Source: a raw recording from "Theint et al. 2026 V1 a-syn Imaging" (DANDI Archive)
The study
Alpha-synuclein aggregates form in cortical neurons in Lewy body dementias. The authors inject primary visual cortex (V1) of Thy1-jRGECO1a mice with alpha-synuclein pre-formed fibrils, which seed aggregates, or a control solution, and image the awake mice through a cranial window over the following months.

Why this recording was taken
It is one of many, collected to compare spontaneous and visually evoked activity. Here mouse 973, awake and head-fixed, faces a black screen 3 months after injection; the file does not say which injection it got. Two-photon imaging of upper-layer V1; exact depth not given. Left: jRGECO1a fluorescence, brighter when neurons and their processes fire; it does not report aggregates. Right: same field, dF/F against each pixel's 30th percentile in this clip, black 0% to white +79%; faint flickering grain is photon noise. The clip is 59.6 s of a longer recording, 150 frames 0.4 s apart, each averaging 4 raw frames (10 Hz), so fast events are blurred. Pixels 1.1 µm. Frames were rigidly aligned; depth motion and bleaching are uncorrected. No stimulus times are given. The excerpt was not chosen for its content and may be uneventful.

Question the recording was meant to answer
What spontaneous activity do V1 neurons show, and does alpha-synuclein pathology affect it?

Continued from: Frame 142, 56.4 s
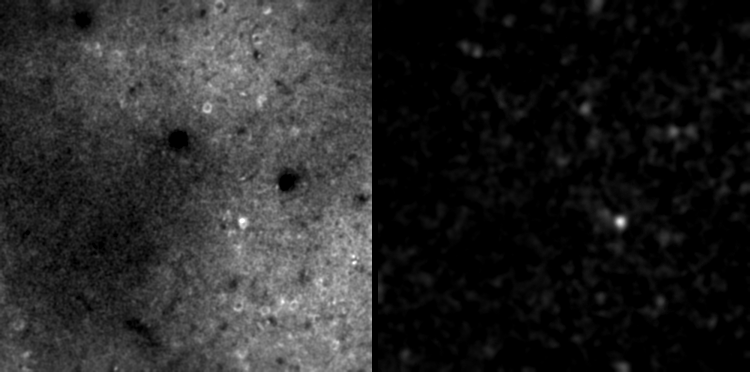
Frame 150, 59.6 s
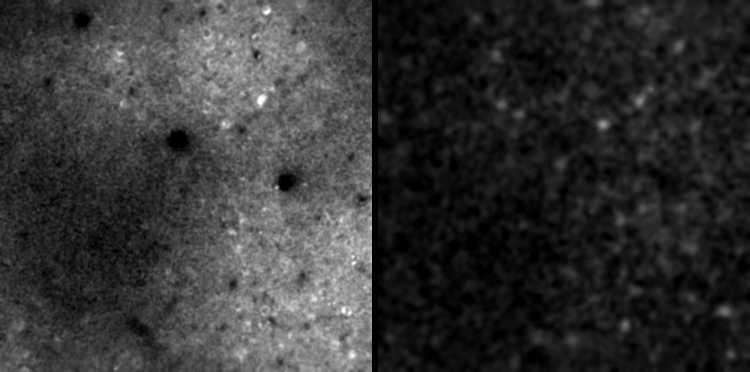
The network falls into a short, shallower lull, then enters a shared active state that is still running as the clip ends. The late-firing soma keeps only a weak residue by 56.8 s. That abrupt loss favours continued spiking through 56.4 s over slow calcium clearance. At 57.6 s almost every neuron lies below baseline, with neuropil about 6% down and only faint low signals.

Neuropil calcium rises across the field within 0.4 s at 58.0 s, alongside a filled soma low on the brighter side, which lies some 50 µm from the strong low cell and is a different neuron. It holds at 58.4 s as a cell on the dimmer side above the central vessel bursts. By 59.2 s the low soma has dropped by half and the other has faded, and scattered upper cells lead; now most of those have dimmed and one above and between the central vessels stands out, while neuropil remains raised by about 8%.

Common drive probably recruits successive subsets, but low rings fade as upper rings appear by 59.2 s, so slight refocusing may contribute. These irregular fluctuations alone cannot reveal an alpha-synuclein effect.

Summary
Upper-layer excitatory neurons alternated between shared activity and quiet. Spiking admits calcium, which brightens jRGECO1a; neuropil sums many processes, while somata report individual cells. Neuropil calcium swung between about 15% below and 22% above its usual level, together in every quarter of the field. It rose from baseline about a dozen times, the exact number depending on the threshold. Some states were brief (0.0-1.6, 6.4-7.6, 18.0-18.8 s); others were long, with several surges (24.0-29.2, 33.2-38.4, 41.2-49.2, 50.8-53.6 s). Some rises and falls took one 0.4 s step. The deepest lulls, at 4.0-4.4, 20.0 and 40.4 s, left nearly every cell at or below baseline. Spacing was irregular.

Within active states, neurons took turns, some rejoined in later ones, and a few fired during quiet neuropil. Common drive acting on overlapping subsets through recurrent connections would fit; arousal was not measured. Vessels kept their positions and outlines, so large tissue shifts did not create these events, but small depth changes and blood-volume changes cannot be excluded.

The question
Partly. The movie shows spontaneous activity well: sparse somatic bursts superimposed on irregular, field-wide neuropil fluctuations. The frame at 0.0 s shows a few active cells; 28.8 s shows isolated firing in nearly quiet neuropil; 20.0 s shows a deep lull; 45.2 s shows a shared state with strong somatic firing.

It does not answer whether alpha-synuclein pathology affects this activity. The injection is unknown, aggregates are not labelled, and this is one mouse at one time point. Another clip of this mouse and clips of two other mice show similar field-wide fluctuations, somewhat smaller, but their injections are unknown too, so none serves as a control. Neither the strong bursts nor the deep lulls can be called abnormal.

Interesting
1. *One conspicuous neuron bursts with different neighbours.* The strong low cell was bright alongside one neighbour around 16.8 and 18.8 s, and alongside another at 45.6-46.8 s. Its overlap with the first (nine frames, about five expected from shifted traces) is not clearly beyond chance, and nearby cells were no better correlated than distant ones. Shared drive is enough to explain it; special coupling is unsupported. Confidence is moderate. Test with longer, faster, neuropil-subtracted recordings, then single-cell photostimulation.

2. *One soma outlasts shared drive.* The same cell stayed bright at 36.4-36.8 and 56.4 s as neuropil fell, but at 38.0 s it dropped out while neuropil was still raised. It may have persistent excitability or distinct input. Confidence is low: two events. Test by tracking it over long sessions with targeted electrophysiology.

3. *Neuropil and somata partly dissociate.* Strong somatic bursts usually accompany raised neuropil, but neuropil stayed raised at 48.0-48.8 s after most had faded, and bursts persisted at 17.6 s as it dipped. In V1 layer 2/3, neuropil signals were also found to be far more coherent across cortex than cell pairs [PMC5519560], perhaps reflecting incoming axons. Confidence is moderate. Test with multi-plane imaging, axon-targeted indicators, pupil and running records, and a calcium-insensitive fluorophore to separate motion and blood absorption.

